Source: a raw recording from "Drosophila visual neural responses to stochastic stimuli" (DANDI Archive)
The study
The authors image neurons of the motion-detection circuit in the optic lobe of living Drosophila by two-photon microscopy during visual stimulation. They alter ion channel expression in single cell types to ask how input timing sets the speed tuning of direction-selective T4 (light edges) and T5 (dark edges) cells.

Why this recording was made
It is one of many; by its label, a genetic control with the CT1 driver but no manipulation, from a female fly. CT1 is an amacrine cell that inhibits T4. T4 and T5 express GCaMP6f, brighter as calcium rises. Left: fluorescence, fixed contrast. Right: dF/F against each pixel's 25th percentile, from -100% (black) to +416% (white), so unchanged areas are dark grey. The clip covers 0 to 59.69 s, the start of a longer recording: 195 frames, each averaging 4 raw frames at a stated 13 Hz (about 0.31 s per frame), so faster changes are blurred. Frames appear already motion-corrected; 311 of 780 raw frames with large shifts were moved back, leaving black margins and possible jumps. Stripes or uniform flicker are probably stray stimulus light. The session included sine-wave gratings, but stimulus identity and times in this clip are not stored. Scale and orientation are unknown.

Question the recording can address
Does fluorescence in T4 and T5 change during this minute, and if so where, when and for how long?

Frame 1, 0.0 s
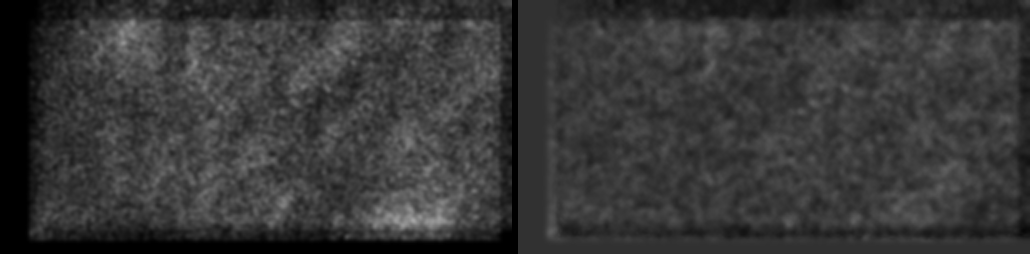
T4 and T5 neurons are where the fly's visual system first becomes strongly direction-selective: T4 responds to moving light edges and T5 to dark ones. From other work, T4 dendrites in the medulla and T5 dendrites in the lobula combine excitatory and inhibitory inputs that differ in position and timing, so motion in the preferred direction depolarizes the cell and lets calcium in. Their axons then sort by preferred direction into four layers of the lobula plate. CT1, a single wide amacrine cell with many locally acting compartments, supplies part of the inhibition to T4. The study alters ion channels to test how input timing sets speed tuning; this unmanipulated control shows the normal response.

At the start, T4 and T5 appear to be near their resting calcium level. GCaMP6f is dim and grainy across the neuropil, and dF/F is mostly close to baseline, without a sharply bounded active patch. The brighter areas, near two opposite edges and in a faint diagonal band between them, stand out much less in dF/F, so they probably reflect denser labelled processes or more indicator. The slight dF/F elevation near the lower bright area could be weak activity or noise. Individual cells and layers cannot be identified.

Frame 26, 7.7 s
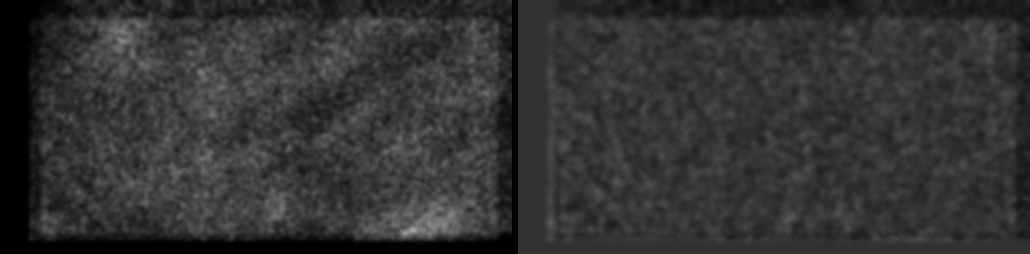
T4 and T5 show no sustained or localized calcium response over these 7.7 s, so the population stays close to rest. GCaMP6f dF/F remains grainy and nearly uniform, and the slight elevation near the lower bright area has gone, which makes noise or movement a likelier explanation than activity. Thin bright lines that briefly appeared in dF/F followed the tissue's shifting borders, so they are not calcium signals.

The two brighter areas persist without a matching dF/F rise, supporting the idea that they hold more labelled processes or indicator. The faint bright diagonal band noted at the start has not lasted; a darker diagonal strip is now clearer, probably tissue with few labelled processes brought into view by a small movement of the brain.

Quiet could mean no effective motion stimulus was shown. Brief or sparse responses could also be lost in the noise and the averaging, so silence in individual cells is not established.

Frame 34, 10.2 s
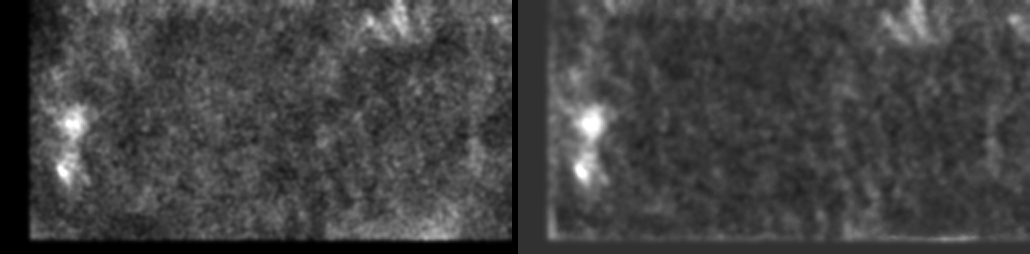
A few small groups of T4 or T5 processes have probably gone from rest to strong calcium entry, while most of the neuropil stays quiet. Two neighbouring spots near one side are barely visible at 9.2 s, then brighten in place by 9.8 s to near the top of the dF/F scale and stay bright at 10.2 s. A finger-like cluster at another border, shaped like neurites, brightens more weakly over the same period. An earlier, smaller spot at the opposite border grew from 8.6 to 9.2 s and had largely faded by 10.2 s.

Such staggered, local rises would fit motion or an edge reaching the receptive fields of different columns in turn, with voltage-gated channels admitting calcium, but no stimulus record confirms this.

A focus shift could also contribute: the dark diagonal strip and one of the older bright areas fade as the spots appear, so new processes may be entering the plane. A return to baseline with the old landmarks still absent would favour calcium.

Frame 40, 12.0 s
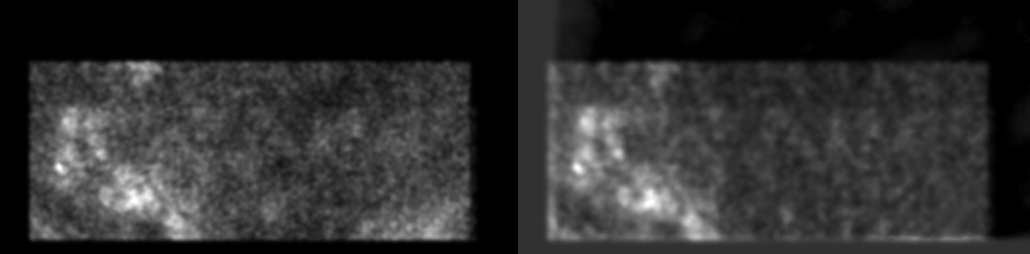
T4 or T5 processes beside the two bright spots now fire, so activity probably starts to spread from one group to its neighbours. The spots hold their place and stay bright from 10.2 to 11.7 s, with fine neurite-like branches between and below them. Then, within one averaged frame, they dim and break into smaller puncta while a lumpy diagonal band of processes, barely above baseline at 11.7 s, brightens strongly next to them. Part of the field is lost to realignment at this moment, but the lower bright area keeps its place and form, so neither sideways movement of the brain nor a large change of focus readily explains the new band. A stimulus moving on to the next columns would.

The finger-like cluster fades between 10.5 and 11.1 s while alignment is constant, as a calcium transient would when entry stops.

GCaMP6f usually decays within about a second, so the spots' two-second brightness probably needs continuing calcium entry; bright processes merely held in focus are less likely, since the spots rose in place from baseline. Most of the neuropil remains near baseline.

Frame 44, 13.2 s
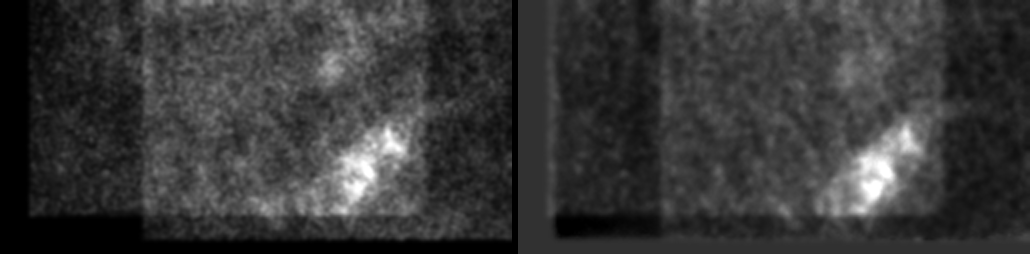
T4 and T5 processes pass calcium activity from one group to the next along a curved row, as expected if a moving pattern crosses neighbouring columns of the retinotopic map. From 12.0 to 12.3 s the puncta and diagonal band dim while a brighter pair of spots appears beyond them, yet one small punctum and the weak patches at other borders stay put. Fading in place over roughly 0.3 to 0.9 s suits GCaMP6f decay.

After 12.3 s the pair dims and the front moves progressively farther from the original spots, forming a strong diagonal cluster by 13.2 s; between 12.0 and 13.2 s it covers about half the width of the imaged field. A weaker patch advances in parallel across the dark gap, perhaps T4 or T5 processes of another layer or neuropil seeing the same part of the visual field. Realignment removes parts of the field from 12.0 s, but the lower bright area holds its place to 12.6 s and the upper one is in place at 12.9 s, so displaced tissue cannot account for so large a spread. The cluster's shape at 13.2 s is less certain, because differently aligned raw frames are blended there. Much of the remaining neuropil shows little response.

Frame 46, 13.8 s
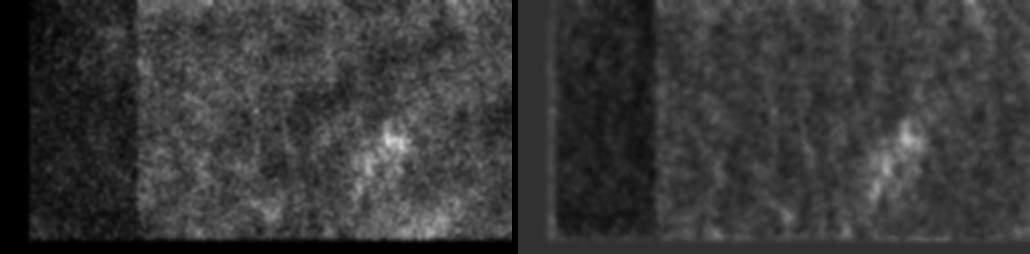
The active T4 or T5 processes probably stop admitting calcium and return toward rest, ending this local burst. From 13.2 to 13.5 s the cluster's near part dims and narrows while its far tip brightens in place, so activity seems to take one more step in the same direction. At 13.5 s it resolves into separate knots and loops with a faint thin branch, like neurites or terminals. By 13.8 s those knots keep their arrangement but have lost most of their dF/F, as GCaMP6f would if calcium were being pumped out or buffered. The weak patch across the gap had already faded by 13.5 s.

Focus still matters: the dark diagonal strip and lower bright area have returned, so the plane may be near its earlier depth. Yet the lower area changes little from 13.5 to 13.8 s while the cluster collapses, favouring calcium decay for this last step. Averaging across a registration shift probably explains only part of the dimming. A passing stimulus remains unconfirmed.

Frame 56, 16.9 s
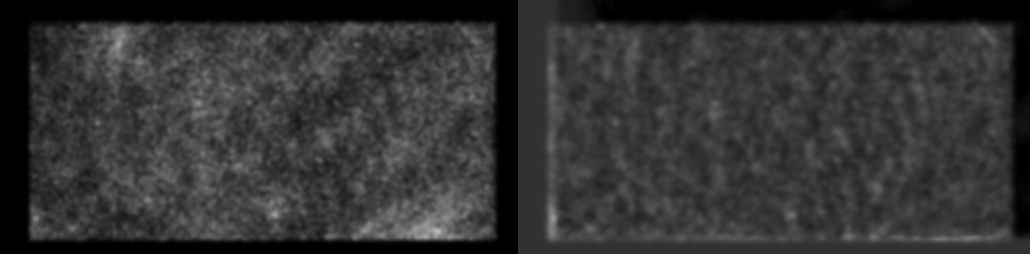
T4 and T5 have returned to near their resting calcium level and stay there, so the burst left no lasting elevation. The last cluster's GCaMP6f signal, already halved at 13.8 s, is below noise by 14.2 s, and dF/F stays grainy and near baseline through 16.9 s, with no patch clearly above noise. Clearance within about 0.7 s of the peak suits GCaMP6f decay once calcium entry stops and pumps and buffers lower it.

The dark strip and the lower bright area were already back at 13.8 s while the cluster still glowed, which supports calcium decay for this final step. The bright area at the opposite edge is whole again at 14.2 s because that part of the field, partly blank before, has been restored; it does not mean that the focus changed. The landmarks then lie where they lay before the burst, so the same tissue is back at rest. Both bright areas persist without a dF/F rise, again suggesting denser labelled processes. The quiet probably means no effective stimulus reached these cells, though weak or sparse responses could be hidden.

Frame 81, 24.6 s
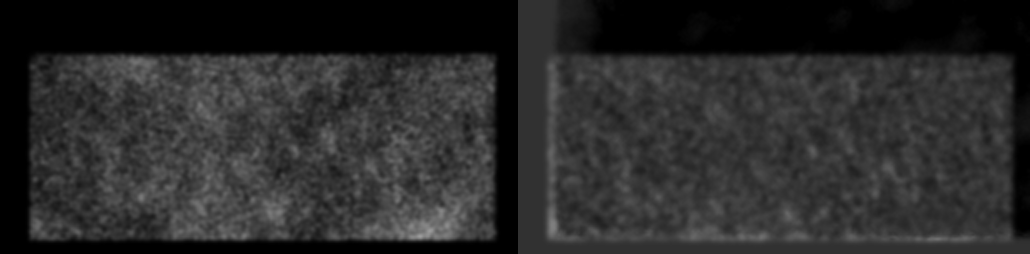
T4 and T5 stay near resting calcium from 16.9 to 24.6 s, with no sustained or localized response. GCaMP6f dF/F remains grainy and close to baseline, and the knots and spots of the earlier burst do not reappear. The dark diagonal strip and lower bright area persist throughout, so roughly the same tissue stays in view and loss of focus is unlikely to explain the quiet. The opposite bright area is dimmer at 24.6 s mainly because realignment has cut part of it off, not because calcium fell.

The blank upper margin at 24.6 s is lost image, while the remaining landmarks lie almost where they were, so a margin of this kind can appear without any bright processes and without much movement of the brain. In other work, T4 and T5 respond little without suitable motion, so these cells probably received no effective stimulus, although transients shorter than about a second, or weak activity in single cells, could be missed.

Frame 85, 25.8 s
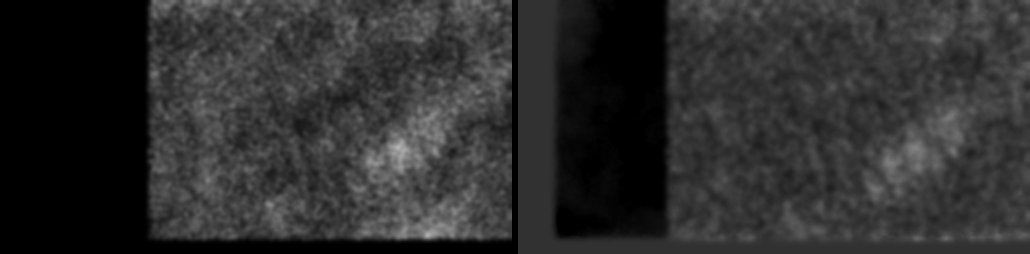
T4 or T5 processes fire a second burst, with calcium rising in neighbouring groups in turn, most likely as a moving stimulus crosses their columns. By 24.9 s GCaMP6f brightens in a patch at the lower margin. By 25.2 s that patch weakens while a diagonal cluster beside it brightens into knots, with another group across the dark strip. The lower patch has faded by 25.5 s, as the diagonal cluster lengthens away from it; by 25.8 s the cluster dims but stays above baseline, and the group across the strip is nearly gone.

The burst follows the last part of the first burst's path, in the same direction and ending at the same diagonal site, but more weakly. A repeatable order in the same processes is what a second stimulus moving the same way over the same columns would produce. Part of the field is lost to realignment from the onset, yet the dark strip and the lower bright area keep their places while activity moves on, so sideways movement is unlikely to be the cause; a small focus change remains possible. The two groups flanking the strip may belong to different layers or neuropils. Direction-selective responses cannot be inferred without stimulus timing.

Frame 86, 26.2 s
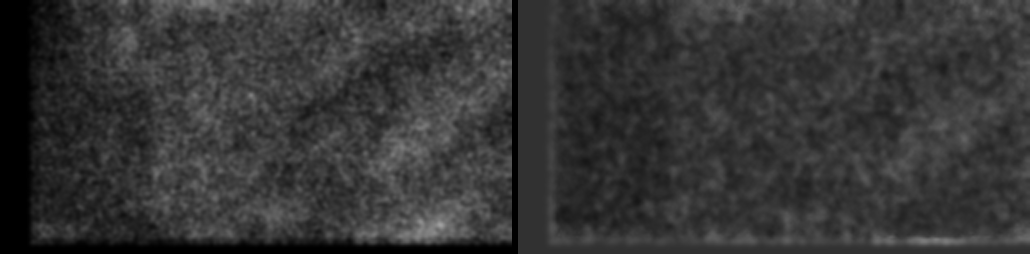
The second burst ends as the T4 or T5 processes in the diagonal cluster stop admitting enough calcium to sustain the signal, and return most of the way to rest. Between 25.8 and 26.2 s the cluster's knots lose most of their GCaMP6f dF/F in place, leaving a faint elevation along the same diagonal, probably the tail of indicator decay as pumps and buffers clear calcium. No neighbouring group lights up, so activity has stopped spreading, as expected if a moving stimulus had left these columns or stopped.

The dark strip and lower bright area stay put while the cluster fades, favouring calcium decay over lost focus. The evidence is not clean, because the registration shift shrinks in this same interval and blending of differently aligned raw frames could soften the knots. The tissue uncovered opposite the cluster looks dim probably because some averaged frames were blank there, so it shows neither inhibition nor a response.

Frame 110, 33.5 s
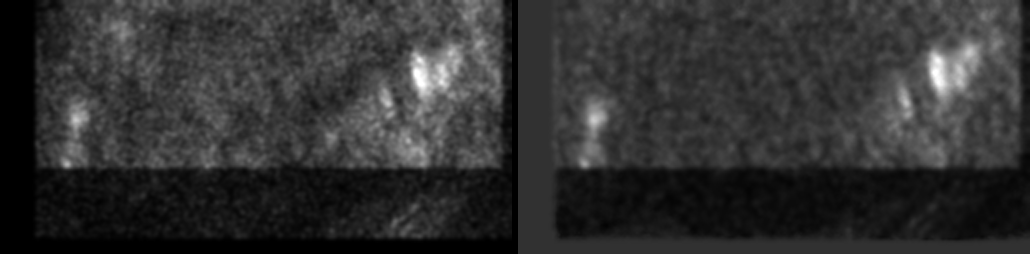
T4 or T5 processes fire a third local burst after about six seconds near rest. The faint diagonal elevation left by the second burst is gone by 27.4 s, as expected once calcium is cleared, and dF/F stays near baseline through 32.6 s. At 33.2 s a faint pair of spots beside the dark strip and a faint group near the opposite border appear together; by 33.5 s both are strong, the pair with a smaller elongated spot beside it, while most neuropil between them stays quiet. A stimulus reaching separate columns or layers at about the same time could do this, but its timing is unknown.

The border group lies where the two bright spots of the first burst lay, so probably the same processes are called on again. The onset at 33.2 s comes while the whole field is still in view; only afterwards does realignment blank the lower margin. Movement large enough to lose part of the field therefore did not bring these processes into view, and bright active processes may have misled the alignment instead. The upper bright area stays in place, so calcium entry is the likelier cause, though a small focus change remains possible.

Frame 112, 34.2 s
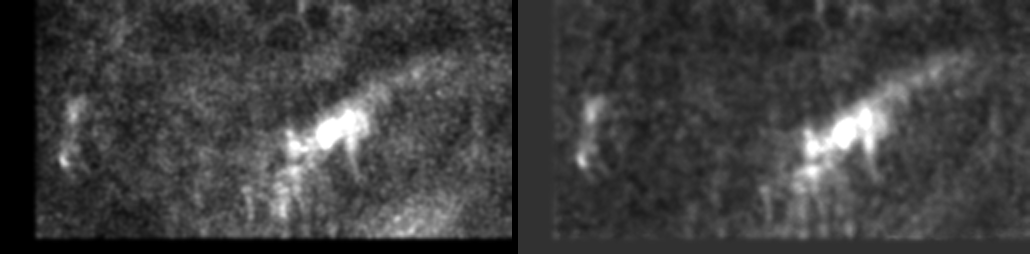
T4 or T5 activity spreads along a diagonal row of processes, with new groups admitting calcium as the first ones decline. A punctum barely above background at 33.5 s brightens in place and, with neighbouring knots, nears the top of the dF/F scale by 33.8 s, while the original pair weakens. By 34.2 s that pair is a faint band, the middle knots stay bright, and a further group lights up beyond them. Activity thus heads toward the border group, opposite to the course of the first two bursts. This would fit a stimulus crossing successive columns the other way, with GCaMP6f's decay leaving the dim trail; a wave travelling through the tissue by a fixed route would not so easily reverse.

The group at the opposite border and the upper bright area hold their places, so sideways movement cannot explain the spread, and the pair's fading in place strengthens the calcium reading. Focus may still have changed slightly by 34.2 s, when dark, ring-bordered profiles appear near the upper margin. Fine branches below the row resemble neurites, but most lie in tissue that was blank at 33.8 s, so their onset cannot be timed.

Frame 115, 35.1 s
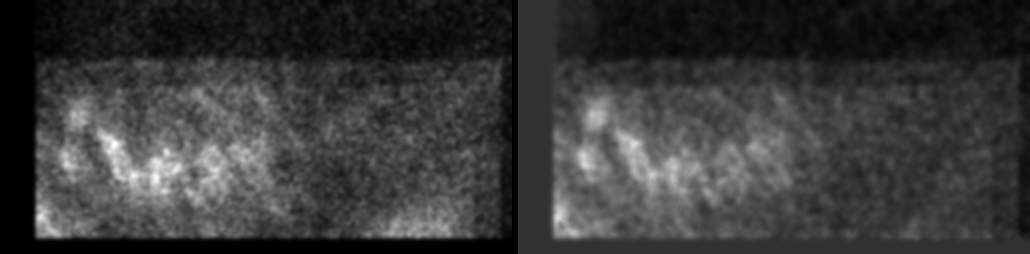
The active T4 or T5 processes keep passing the third burst along their row, toward the group at the opposite border, and calcium falls behind the front. At 34.5 s the upper tail and middle knots dim while a rod-like process and a neighbouring knot, the rod in tissue near baseline at 34.2 s, saturate dF/F. By 34.8 s the strongest signal is in lumpy clusters farther along. At 35.1 s a weaker, broader chain of patches nearly reaches the border group, and the earlier sites are close to baseline.

The border group and the lower bright area hold their places through 35.1 s while the front crosses roughly a third of the imaged field from 34.5 s, so these steps are not sideways displacement. A stimulus sweeping across columns remains the likeliest cause, and the front moves at about the pace of the first burst, in the opposite direction. The fine branches and ring-bordered profiles vanish by 34.5 s, so focus may have changed a little. The dark upper strip is missing tissue, not inhibition. The weaker signal at 35.1 s could mean fewer active cells, blending of shifted frames or decay.

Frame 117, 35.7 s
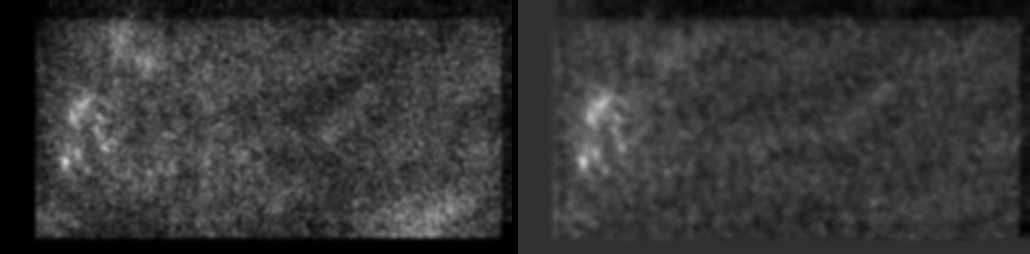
The third burst takes one more step along its row and then largely ends, as T4 or T5 processes clear calcium behind the front. By 35.4 s the trailing patches fall close to baseline, while the segment nearest the border group brightens into a lumpy rod near the top of the dF/F scale. By 35.7 s the rod has shrunk to faint knots, a drop fast enough for GCaMP6f decay.

The border group stays bright in nearly the same place, now as separate puncta. Having lasted over two seconds, it probably has continuing calcium entry, perhaps from a longer stimulus or a different layer, unless it holds bright processes in focus.

The upper bright area returns at 35.7 s as the lost margin is restored, and the lower one keeps its form throughout, so a large change of focus is unlikely, although slight realignment may exaggerate the decay. The order along the row still fits a stimulus crossing columns, though none is confirmed.

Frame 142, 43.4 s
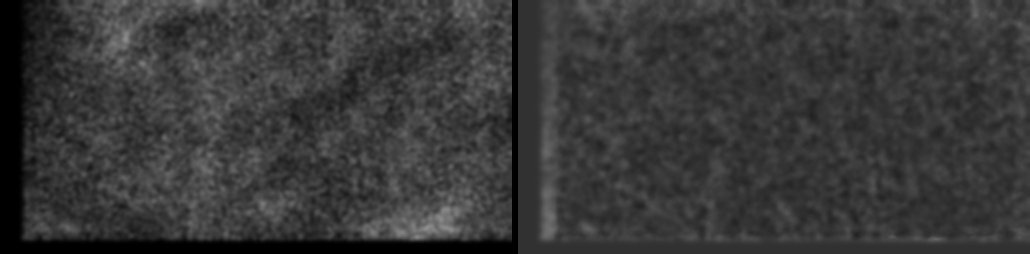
The last active T4 or T5 processes, the group at the border, stop admitting calcium and the population returns to rest, ending the third burst. The group's knots are bright at 35.7 s but leave only a doubtful trace in dF/F at 36.9 s and nothing above noise by 38.2 s, so GCaMP6f clears within about a second, as expected once calcium entry stops and pumps and buffers take over.

At 39.4 s the alignment nearly matches that at 35.7 s and both bright areas and the dark strip are in view, yet the group is absent. This weakens my alternative of steadily bright processes held in focus and favours continuing calcium entry during the burst, though a small depth change remains possible.

No localized response appears at the later times sampled through 43.4 s; bright dF/F lines at the margins follow shifting borders. The cells probably receive no effective stimulus, but brief transients between samples could be missed.

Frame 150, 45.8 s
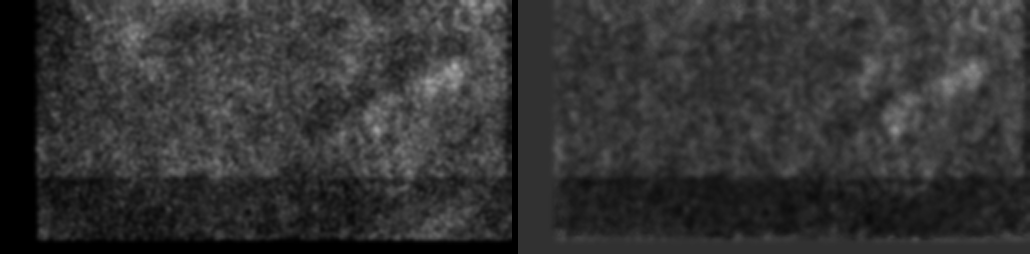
One T4 or T5 process, or a small bundle, fires alone and recovers, then a fourth burst probably begins elsewhere about two seconds later. At 43.7 s a bent, lightly branched neurite near the lower border brightens from baseline within about 0.3 s, is weaker at 44.0 s, and leaves only a doubtful trace by 44.3 s. Alignment barely changes at its onset, and the dark strip and both bright areas stay in view, so this is good evidence for a brief calcium transient, though a short focus change cannot be excluded. Its isolation could mean spontaneous activity or a small stimulus reaching few columns.

The population is quiet again through 44.9 s. Weak, diffuse GCaMP6f elevation then appears near the upper border at 45.5 s, while the whole field is still in view, followed at 45.8 s by two stronger patches beside the dark strip. These fit new calcium entry near the place where the third burst began. Part of the field is lost to realignment only from 45.8 s, so that loss cannot have caused the onset. The dim lower band is probably partly blank averaged frames, not inhibition.

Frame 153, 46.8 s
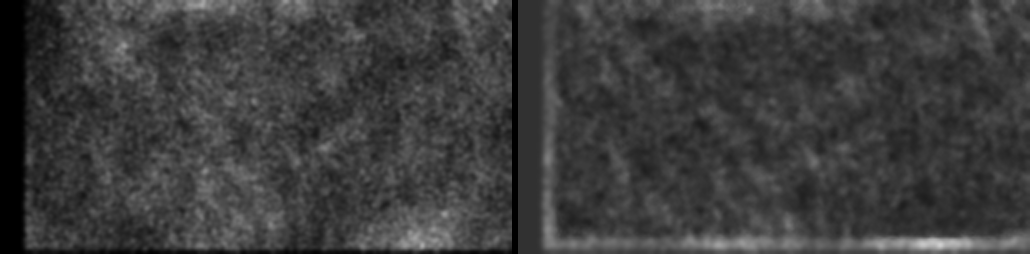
T4 or T5 processes carry a fourth burst, weaker than most, along the edge of the dark strip, in the same direction as the third burst and opposite to the first two. The farther of the two patches weakens by 46.2 s, while the nearer one joins into a narrow, knotted band. By 46.5 s the strongest GCaMP6f signal lies farther along the same diagonal, with a fainter trail behind it. By 46.8 s the band has gone, leaving only a doubtful spot near its leading end and a slight, diffuse elevation elsewhere.

A stimulus crossing successive columns would give this order, and a fall to near baseline within about 0.3 s suits a small transient decaying. The lower bright area and the dark strip shift only slightly between 45.8 and 46.5 s, far less than the active band advances, so displacement cannot account for the spread. Blending of differently aligned raw frames may still soften the band and weaken it. The bright dF/F along the lower margin at 46.8 s marks the shifting border, not a new response.

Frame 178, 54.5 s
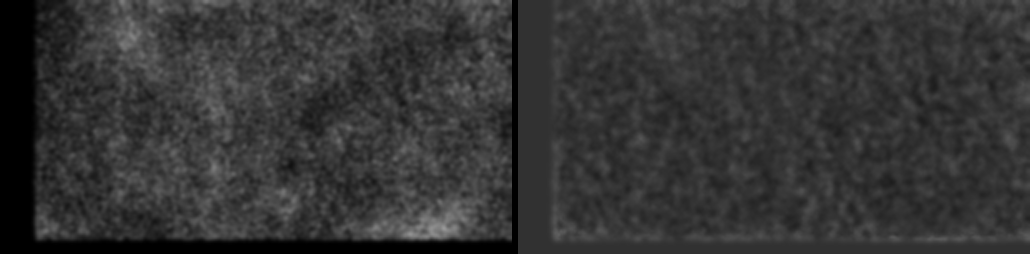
T4 or T5 processes finish the fourth burst near the border group, then the population rests through 54.5 s. A patch of processes close to that group appears faintly at 47.1 s, brightens at 47.4 s with a sharp knot at one side, and is nearly gone by 47.7 s. It lies farther along the course of the fourth burst, where the third burst also passed, and activity takes about 0.9 s to get there from its position at 46.5 s, as it did over the same stretch in the third burst. A stimulus moving on at the same speed, with weak responses in between, probably explains this.

GCaMP6f dF/F is at baseline by 48.0 s, so pumps and buffers clear the calcium within about half a second. A faint patch near the upper bright area at 52.0 s barely exceeds the noise and is absent by 53.2 s, so it is not secure activity. Both bright areas and the dark strip stay in view with only small shifts, so lost focus is unlikely to explain the quiet. Similar rests of roughly 6 to 11 s separated the earlier bursts, probably because no effective motion reached these cells. Brief or weak transients could still be missed.

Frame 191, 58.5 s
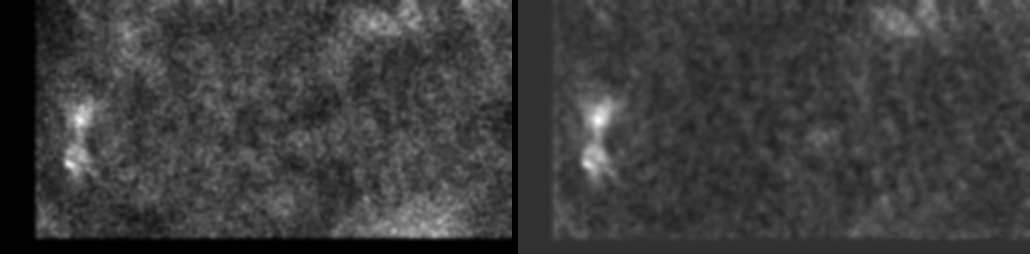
T4 or T5 processes begin a fifth burst after about 10 s of rest, with strong calcium entry in one small group and weaker entry in another. GCaMP6f dF/F stays near baseline through 57.8 s. At 58.2 s two weak spots appear beside one border, and by 58.5 s they form two knots joined by a thin neck, with short branches like a neurite or terminal, near the top of the dF/F scale, while a separate patch near the upper border rises modestly. The rise takes at most about 0.6 s, fast enough for depolarization to open calcium channels, and suggests that a stimulus reached separate columns or layers.

Both sites have fired before: the knots lie where the paired spots of the first burst and the border group of the third were, and the upper patch lies where the finger-like cluster of the first burst was. The same processes, or close neighbours, are therefore probably driven again, as in the opening of the first burst. Alignment is almost the same as at 54.5 s, and both older bright areas stay in place, so sideways movement cannot easily explain this onset. The dark strip is less distinct, so a small change in depth remains possible. Spread and decay are not yet visible.

